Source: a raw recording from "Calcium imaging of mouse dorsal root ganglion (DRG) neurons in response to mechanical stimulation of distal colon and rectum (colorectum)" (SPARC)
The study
The authors record mouse dorsal root ganglia (T12 to S1), ex vivo and still connected to the colorectum, during distension (15 and 60 mmHg), mucosal shear (20-30 ml/min flow) and chemical stimuli, to characterise colorectal sensory neurons and map their location.

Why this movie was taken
It is one of many such recordings, not chosen for what it shows. L1 ganglion, female mouse, 16.7 weeks, saline group. VGLUT2 sensory neurons express GCaMP6f (brighter when calcium rises); widefield. The stimulus, read from the file name, is mucosal shear; onset times are not recorded. Top: fluorescence, reduced in size. Bottom: same field, aligned, each spot's rise over baseline relative to its surroundings (black none, white 4%), lightly smoothed; it hides field-wide changes, and focus shifts, movement or debris can light it up. Rings or crescents there during tissue shifts are probably dust. 175 frames, 0 to 34.8 s (about 0.2 s apart), one in 12 of 2100 kept, so brief events can be missed. Scale not recorded; the record's pixel size and frame rate do not fit this file. Only a small share of the neurons serve the colon.

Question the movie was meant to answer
Do any neurons in this ganglion change their calcium signal during mucosal shear of the colorectum, and if so which, where and when?

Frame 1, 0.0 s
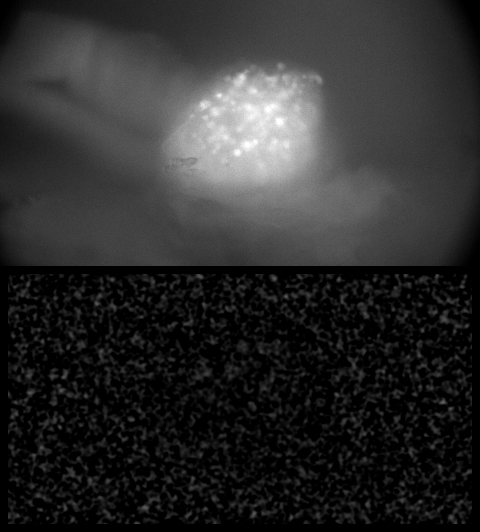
This L1 dorsal root ganglion holds the cell bodies of sensory neurons whose axons split, one branch running to the periphery and the other to the spinal cord. A small minority of them supply the colorectum, which thoracolumbar ganglia generally reach through the lumbar splanchnic nerves. When flow shears the mucosa, mechanically gated channels in sensitive endings should depolarize them. If spikes reach the ganglion and invade the soma, voltage-gated calcium channels open and GCaMP6f brightens within a fraction of a second, then fades more slowly as calcium is cleared. Shear is a light stimulus, so probably only a few scattered cells would answer, while neighbours serving skin, muscle or other viscera stay silent.

At this moment the ganglion appears to be at rest. Many round VGLUT2 neurons are already visible, densest toward one margin, but their steady brightness mostly reflects GCaMP6f amount, resting calcium and focal depth, not firing. The hazier remainder probably contains deeper, out-of-focus somata and axons. The rise map shows only fine speckle, inside and outside the ganglion alike, with no soma-sized spot standing out. No neuron is detectably active yet, and whether flow has begun cannot be told.

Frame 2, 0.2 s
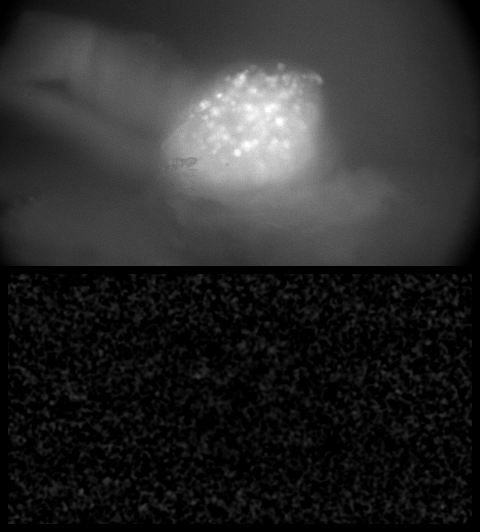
The L1 neurons stay essentially quiet over this fifth of a second. The same VGLUT2 somata keep the same relative brightness, and the faint speckle weakens both inside the ganglion and in the tissue and bath around it. Calcium clearance from neurons could not dim places that hold no somata, so that fading is camera noise rather than cells recovering from firing. As the speckle drops, one small patch beside a bright soma on the ganglion's flank is left slightly above it, at well under one percent, too weak and too brief so far to call a response.

The interval still says something: GCaMP6f usually takes a few hundred milliseconds or less to lose half its signal after a brief spike burst, and longer after a sustained one, so a sizeable response in an in-focus soma just before this frame would probably still show. One or two spikes in a deep cell, blurred by overlying tissue, could be missed. Silence here cannot separate colon afferents that ignore shear from ones not yet stimulated.

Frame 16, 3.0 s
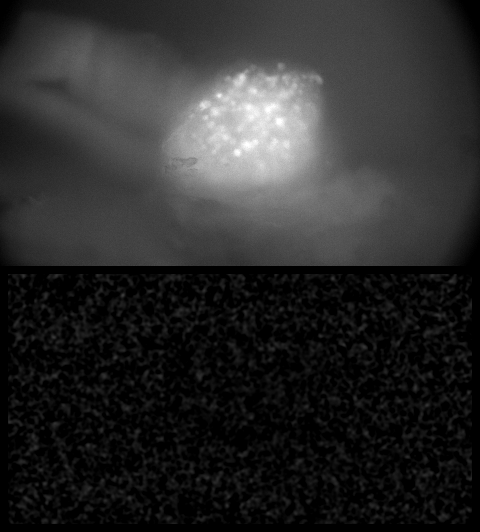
The L1 neurons remain mostly at rest through these three seconds. The VGLUT2 somata keep their relative brightness, and most of the rise map holds speckle that rearranges from moment to moment, slightly weaker over the ganglion than over bath and surrounding tissue. One place is less random: a small spot beside a bright soma on the flank stays in position from the start to about 1.2 s, drops into the speckle, and recurs from about 2.6 s, never exceeding 0.8 percent.

That spot is somewhat smaller than a soma and far weaker than sustained firing should give. A colon afferent firing steadily would stack calcium from successive spikes, because its soma clears calcium more slowly than the spikes arrive, and should fill as a lasting bright disc. None does, so no in-focus neuron appears to be firing in a sustained way. That fits sensory neurons in general, whose somata are mostly quiet without input from their endings. Either flow has not begun, or it has not yet driven any visible cell; sparse single spikes could still go undetected. The ganglion also holds its position and focus, leaving a steady baseline for judging later rises.

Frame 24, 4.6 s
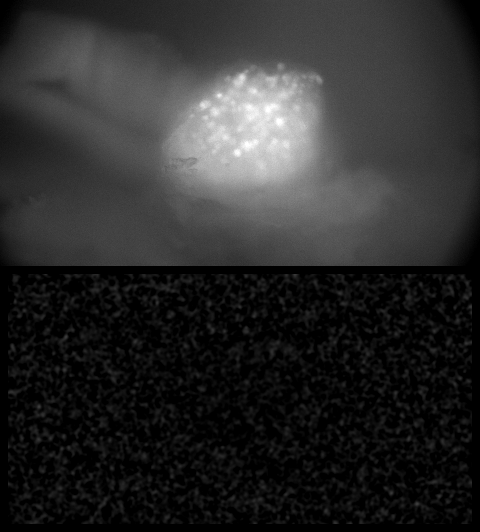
The L1 neurons show no convincing response over this interval. The VGLUT2 somata keep their relative brightness, and by the end no cell-sized rise stands out from the speckle.

The small spot beside a bright soma on the ganglion's flank, within the densely populated side, stays put from 3.0 to 4.0 s, peaks at about 0.8 percent near 3.8 s, and is gone by 4.4 s. Because it holds its position it is less easily dismissed as camera noise, and a few spikes invading that soma could lift GCaMP6f this little. However, a spike-driven transient usually rises sharply and then decays, whereas this one hovers, and it is somewhat smaller than a soma. The ganglion as a whole shifts too little sideways to account for it, since that should change this spot by only about a tenth of a percent, but a tiny movement or focus change of one cell's edge could do so. I would not count it as firing. If the cell is a shear-sensitive colon afferent, continued flow should drive a larger, filled rise there.

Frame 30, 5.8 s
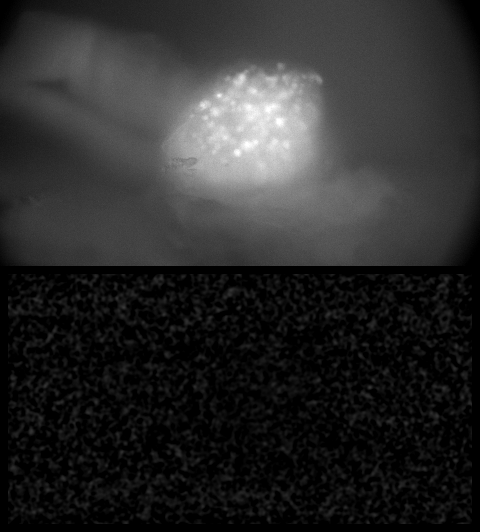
The L1 neurons stay silent for another 1.2 s. The VGLUT2 somata hold their relative brightness, and no cell-sized rise persists among speckle that reshuffles from moment to moment. The speckle is, if anything, weaker over the ganglion than over the dimmer tissue and bath, as expected of photon noise, so even a rise of a percent or so lasting several frames in an in-focus soma should stand out.

The doubtful spot beside the bright flank soma does not return. A shear-sensitive afferent under continuing flow would probably fire again and build up calcium, so its absence weakens the case for a response there, though a single brief discharge cannot be excluded. Flow may not have started yet, or the few colon afferents here may be unresponsive to this light stimulus, or lie too deep to be seen.

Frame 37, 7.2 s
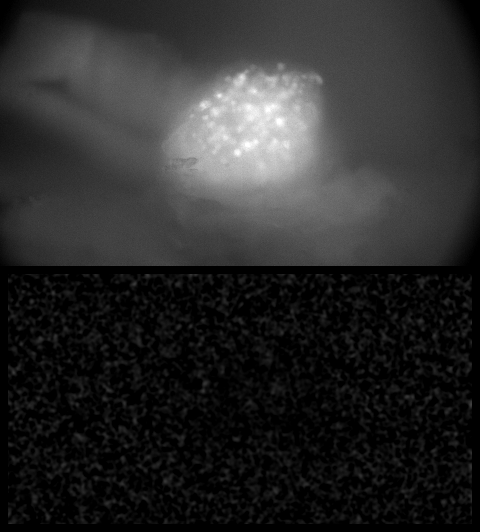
The L1 neurons remain silent, and the one sudden change, on the densely populated margin, is a movement rather than a calcium response. A small elongated spot among the marginal somata is absent at 6.4 s, peaks at about 1 percent at 6.8 s, is fainter at 7.0 s and gone by 7.2 s. In the same frames the soma right next to it dims by a percent or more, and both recover together. Calcium entry in one cell cannot dim its neighbour's edge, whereas a cell or particle shifting briefly would brighten one side and darken the other.

When it is over, both places have settled at slightly different levels from before, the spot a little dimmer and its neighbour a little brighter, as expected if the marginal tissue did not return exactly to its old position. Such loosely held cells at the margin will be poor witnesses for later firing. A fainter fleck on the flank at 7.2 s barely exceeds speckle. No neuron shows the lasting calcium build-up of sustained firing.

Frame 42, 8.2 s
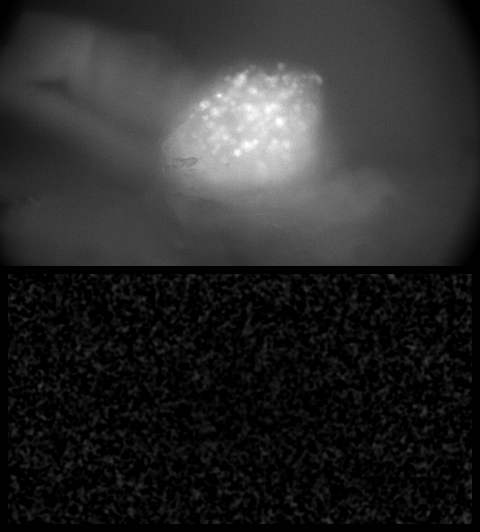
The L1 neurons are quiet again for most of this second. The VGLUT2 somata hold their relative brightness and position, and the faint speckle keeps rearranging with its strongest flecks mostly outside the ganglion rather than over its cells. The densely populated margin stays dark after its brief shift.

At the very end the small spot beside the bright flank soma, last seen clearly near 4 s, comes back: it is just above the speckle at 8.0 and 8.2 s, at about 0.6 percent. A return to the same place makes random noise less likely. It could be a few spikes reaching one soma, since intermittent firing would brighten the same cell each time, or a structure there that is unusually sensitive to small movements. A shear-sensitive afferent under steady flow would probably lift GCaMP6f well beyond this, unless its ending adapts quickly. So far no neuron here has given a clear calcium signal, and with the flow onset unknown this may still be baseline.

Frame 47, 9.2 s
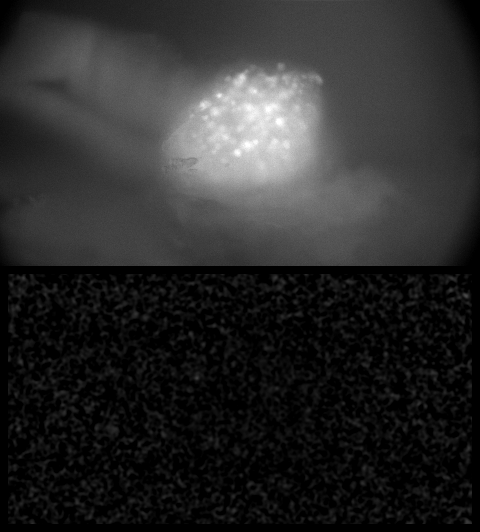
The L1 neurons still show no convincing calcium response. The VGLUT2 somata keep their relative brightness through this second, and the densely populated margin stays dark.

The one thing to follow is the small spot beside a bright soma on the ganglion's flank. It holds its place in every frame from 8.2 to 9.2 s and creeps up from about 0.6 to 0.7 percent. So slow a climb is not what one spike burst would give, because GCaMP6f rises within a fraction of a second. Low-rate firing, with each spike adding a little calcium before the last is cleared, could do it, and so could a small drift in focus or position at the bright cell's edge. The spot is also somewhat smaller than a soma. It lies at the place that glowed in the first seconds, which makes it more interesting than a random fleck, but does not link it to shear.

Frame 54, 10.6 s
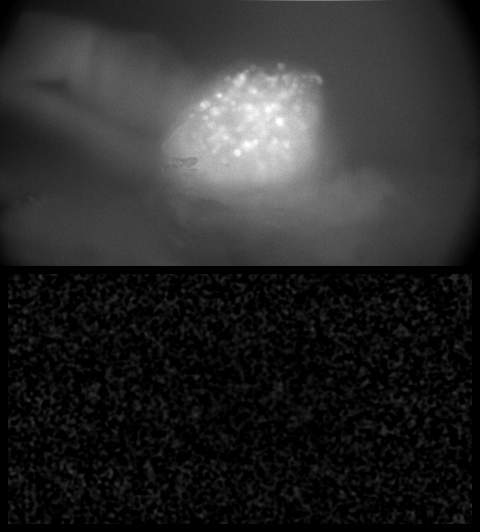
One L1 neuron on the flank may have given a small, slow calcium rise. The spot beside the bright soma goes on climbing, peaks at just over 0.8 percent at 9.4 to 9.6 s, then fades steadily and is barely above the speckle by 10.6 s. The whole episode has lasted more than two seconds, which rules out random flicker. A few spikes spread over a second or so, followed by calcium clearance, would give GCaMP6f this rounded course; a single burst would rise faster.

The signal at the start of the recording came from the same place, so the same cell may be firing intermittently, perhaps without any stimulus. Against that, the spot is somewhat smaller than a soma and never fills into a disc, so a tiny focus or position change at the bright soma's edge is still possible, although other bright somata show no matching change. Farther down the flank, several cell widths away, a second and broader glow is just beginning after 10.0 s. The remaining VGLUT2 neurons stay quiet, and with flow onset unknown neither site can be called a shear response.

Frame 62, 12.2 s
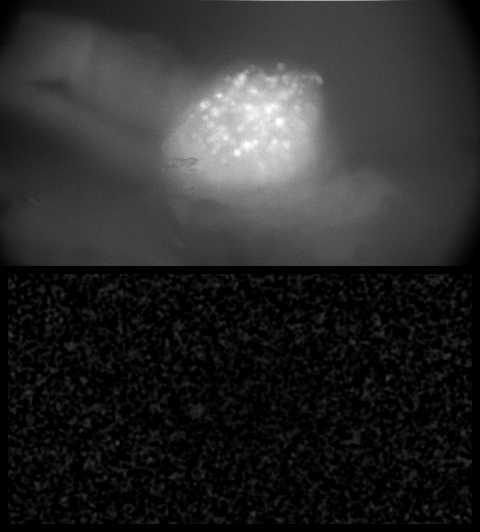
One L1 neuron on the flank may be raising its calcium, by a very small amount. A faint glow already flickers at one place there from 10.6 to 11.4 s, firms up near 11.6 s, and becomes a round, soma-sized spot at 12.0 s that is still present at 12.2 s. It lies where the crowded somata thin out, several cell widths from the earlier spot beside the bright soma, so it is a different site; that earlier spot shows only a few last flecks up to 11.6 s. Speckle rarely keeps one place and a cell's shape for so long, so this is the clearest candidate yet. Repeated spikes reaching that soma faster than it clears calcium could produce such a build-up, and a slightly deep cell would show it weakly and blurred.

Averaged over a soma the rise is only about half a percent, so firing is not proven. Debris lies close by, although a shifting particle would more likely leave a ring or crescent, or a dark partner, than a filled spot. The other VGLUT2 neurons stay quiet, and any link to shear remains open.

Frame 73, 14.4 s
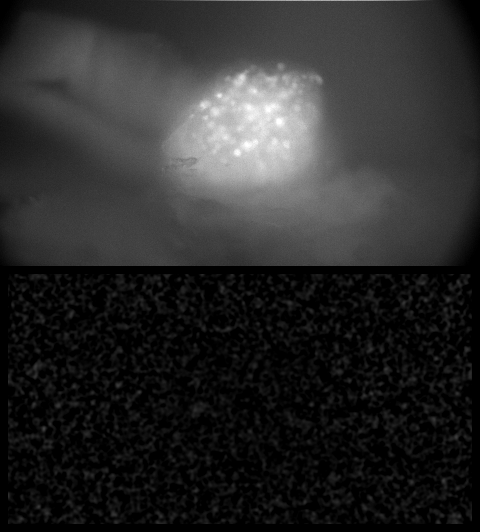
The flank site stays active in this interval but remains hard to read as a firing neuron. The round spot weakens by 12.6 s, is nearly lost at 13.0 s, returns at 13.2 s as a slanted streak, becomes a small crescent at 13.6 s, and fades to a diffuse, roughly round patch by 14.4 s. A soma filling with calcium should brighten as one fixed, filled disc and then decay, because GCaMP6f spreads through its cytoplasm. Here the signal is so weak, about half a percent, that noise alone could reshape much of the outline.

Taken together, the glow covers one patch broader than a typical soma, and no dark partner appears beside it, so a simple sideways shift of a cell or particle does not explain it well. A cell lying deep and blurred, with calcium wavering under low-rate firing, would look like this; so would a slow, local change in focus or in the overlying tissue. It is an unproven candidate. The other VGLUT2 neurons keep their relative brightness, with no cell-sized rise, so there is still no convincing shear response.

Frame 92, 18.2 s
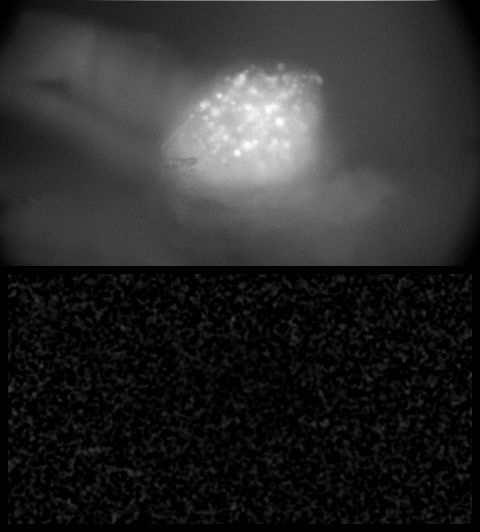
The L1 neurons return to quiet over these four seconds, and the flank candidate dies away without developing into a response. Its diffuse patch shrinks after 14.4 s, but weak flecks of 0.5 to 0.8 percent keep recurring there, slightly above the ganglion's own speckle, until about 17.4 s; by 17.6 to 18.2 s nothing stands out. A soma under continued spike drive should have kept stacking calcium and held a filled, bright disc. So slow and uneven a fading could be calcium clearance after weak firing in a deep cell, though GCaMP6f would normally be down sooner, and a gradual local focus change fits too, so the site stays unproven.

A second, smaller spot flashes nearer the ganglion's tip at 15.2 to 15.6 s, reaching about 0.8 percent for half a second. One brief burst in a soma could do this, but no distinct bright soma is seen there and it does not repeat. The other VGLUT2 somata keep their relative brightness. A faint streak at 18.2 s lies in tissue outside the ganglion, where no somata are visible, so it is not evidence of firing. Halfway through, no neuron has shown a convincing shear response, although brief or deep activity could be missed.

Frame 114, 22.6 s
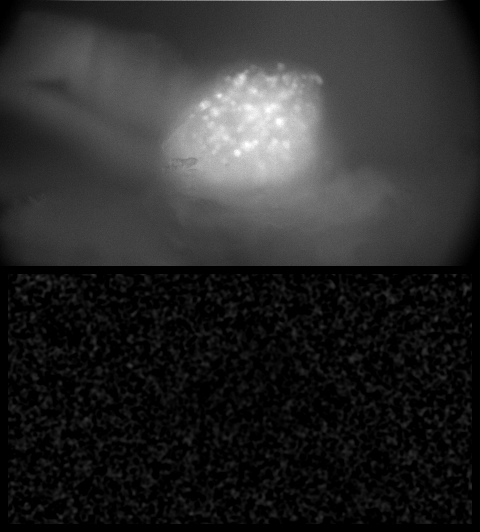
The L1 neurons stay quiet over these 4.4 seconds. The VGLUT2 somata keep their relative brightness, and no cell-sized rise holds its place among speckle that is again weakest over the ganglion itself. Neither the flank site nor the densely populated margin lights up again, and the streak in the tissue outside the ganglion is gone by 19.0 s, as expected of noise or slight movement.

This is now a longer silence than the gaps between the earlier doubtful signals on the flank. A neuron firing intermittently without input might well have fired again by now, so the silence slightly favours small shifts over firing, without ruling out a few isolated spikes. If shear is under way, no visible soma is accumulating calcium from sustained discharge. The colon afferents here may be insensitive to so light a stimulus, already adapted or too deep to see, or flow may not yet have begun.

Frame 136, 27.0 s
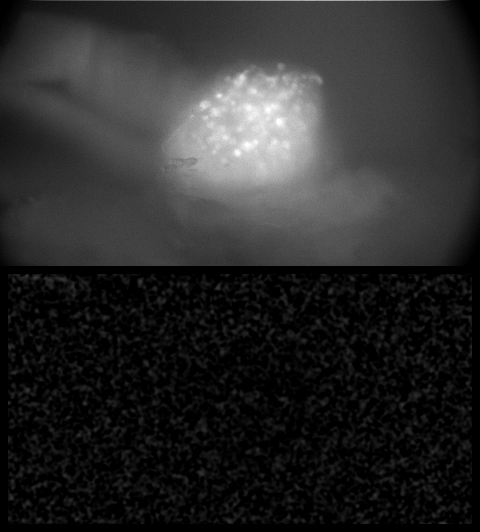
The L1 neurons remain quiet for another 4.4 seconds. The VGLUT2 somata keep their relative brightness, and no cell-sized rise persists at the flank site, on the densely populated margin or elsewhere in the ganglion. A small fleck near 26.2 s falls outside the ganglion, where no somata are visible, and is gone by 27.0 s, so it is not evidence of firing.

The rise map removes changes shared by the whole field, but this is unlikely to hide a colon response: only a few scattered somata should serve the gut, and each would stand out against its silent neighbours. The continuing quiet therefore argues against sustained, shear-driven discharge in any well-focused cell. It cannot exclude single spikes, brief bursts or activity in deep somata, and with flow onset unknown it does not show that the colon afferents here are insensitive to shear.

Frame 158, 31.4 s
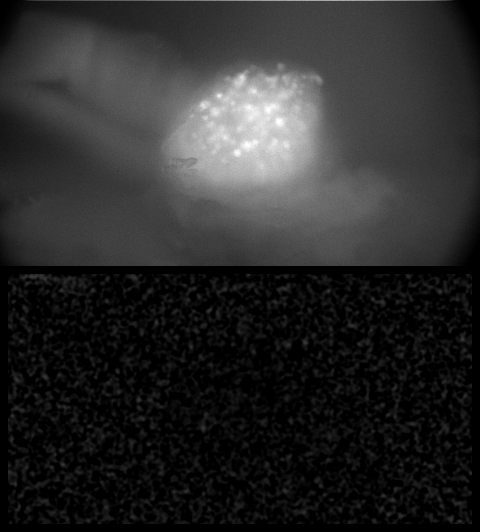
The L1 neurons show no detectable response over these 4.4 seconds, but the loosely held cells at the densely populated margin move again. At 28.8 s one place there dims by about half a percent while the soma beside it brightens. Opposite changes in neighbours point to a small displacement, not to calcium entry. Beside that pair, a fleck near another marginal soma comes and goes from about 27.6 to 30.0 s, strongest at about 0.8 percent near 29.2 s, and shows again at 31.4 s. Since it lies in the same shifting tissue, and smoulders without the rise and decay of a spike burst, I do not count it as firing.

A small spot beside the dark debris on the flank also brightens on and off from 28.0 s, where no soma stands out. The other VGLUT2 somata keep their relative brightness. The early doubtful signals on the flank have now gone more than ten seconds without a convincing return. If flow is under way, that disfavours a visible afferent that keeps discharging throughout shear, since its soma should hold raised calcium. An afferent that fires only at onset and then adapts would be silent now, so its absence here cannot be judged without the onset time.

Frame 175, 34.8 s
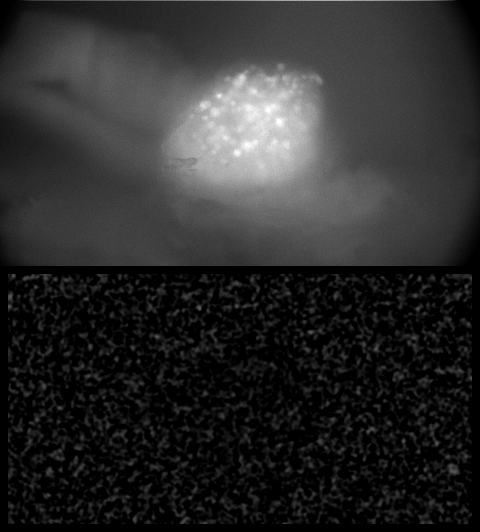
The L1 neurons finish the recording without a detectable response. The VGLUT2 somata keep their relative brightness through these last 3.4 seconds. A spot beside the debris on the flank brightens to about 1 percent at 32.2 s and fades by about 33.2 s; the same spot also flickers in other recordings of this ganglion, at more than one focal depth, so debris is a likelier source than a firing soma. One marginal fleck continues on and off to 34.4 s without a clear rise and decay. At 34.8 s the speckle strengthens over bath, tissue and ganglion alike; somata cannot cause that, and smoothing over fewer frames at the movie's end is a likely reason.

Overall, no neuron here shows a convincing calcium change. The best candidates were two separate places on the flank, one brightest near 9.4 s and the other between about 10 and 17 s; both stayed below one percent and neither filled a soma like a firing cell. Sustained discharge in a well-focused afferent is therefore unlikely. Brief bursts, deep cells or responses before or after this window remain possible, and without the flow onset, insensitivity to shear is not shown.

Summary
This L1 ganglion holds sensory somata, a small share of which send axons to the colorectum. Mucosal shear should open mechanically gated channels in sensitive endings. Spikes invading the soma would then admit calcium and brighten GCaMP6f, with a fast rise and slower decay.

Over 34.8 s the VGLUT2 neurons stayed essentially quiet, and the brighter somata kept their relative brightness to within one or two percent. Two places on the flank gave weak signals, all under one percent. A small spot beside a bright soma was present in the first seconds (to 1.2 s and again from 2.6 to 4.0 s), returned at 8.0 s, peaked near 9.4 s and faded by about 11 s. Several cell widths away, where somata thin out, a broader patch glowed from about 10 s, looked soma-sized at 12.0 s, wavered in outline, and left only flecks by 17.4 s. The first is somewhat smaller than a soma, the second broader and blurred, so neither is a clean cell; weak firing and small local focus changes both remain possible. Sudden changes on the densely populated margin at 6.8 and 28.8 s came with opposite changes next to them, and are movement. The neurons ended without a detectable response.

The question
No neuron showed a convincing calcium change, so the movie answers only partly. It makes sustained discharge in a well-focused soma unlikely, because such a response is easy to see in this preparation: in another shear recording of this ganglion, at a different depth, one soma rises about 2 percent over its surroundings as a filled disc and stays raised for about ten seconds, and in a recording at the same depth, probably during distension, another does the same. At those two cells' positions nothing here exceeds 0.3 percent. The flank candidates cannot be tied to shear, because flow onset is unknown. Silence also fits what is known of this pathway: in mice, mucosal afferents are about 4% of the mechanosensitive splanchnic fibres, mucosal-muscular ones are found only in the pelvic supply, and mucosal afferents are silent at rest and answer light stroking with a brief burst (PMC6288476). Brief bursts between kept frames, deep somata and responses outside this window could be missed, so the ganglion's colon afferents are not shown to be insensitive to shear.

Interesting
1. The ganglion shows almost no spontaneous activity. Its somata may be silent without peripheral input, a useful baseline for comparison with sensitized animals. I am fairly sure for sustained firing, not for single spikes. Testing needs long no-flow recordings, then high potassium or nerve stimulation to prove the quiet cells can respond.

2. A cell that lights up at this depth in the recording that is probably distension stays flat here. It may be a stretch-sensitive afferent that ignores light shear, as most splanchnic classes should, but flow onset is unknown and I am unsure. Repeated, time-stamped distension and shear in one field would classify it.

3. Distinct somata crowd toward one margin, while the opposite side is hazier. This may reflect the usual grouping of cell bodies around axon bundles, or just focal depth; I am unsure. A cleared, whole-ganglion stack with neuronal and axonal labels would decide, and retrograde tracing from the colon would show where its afferents lie.

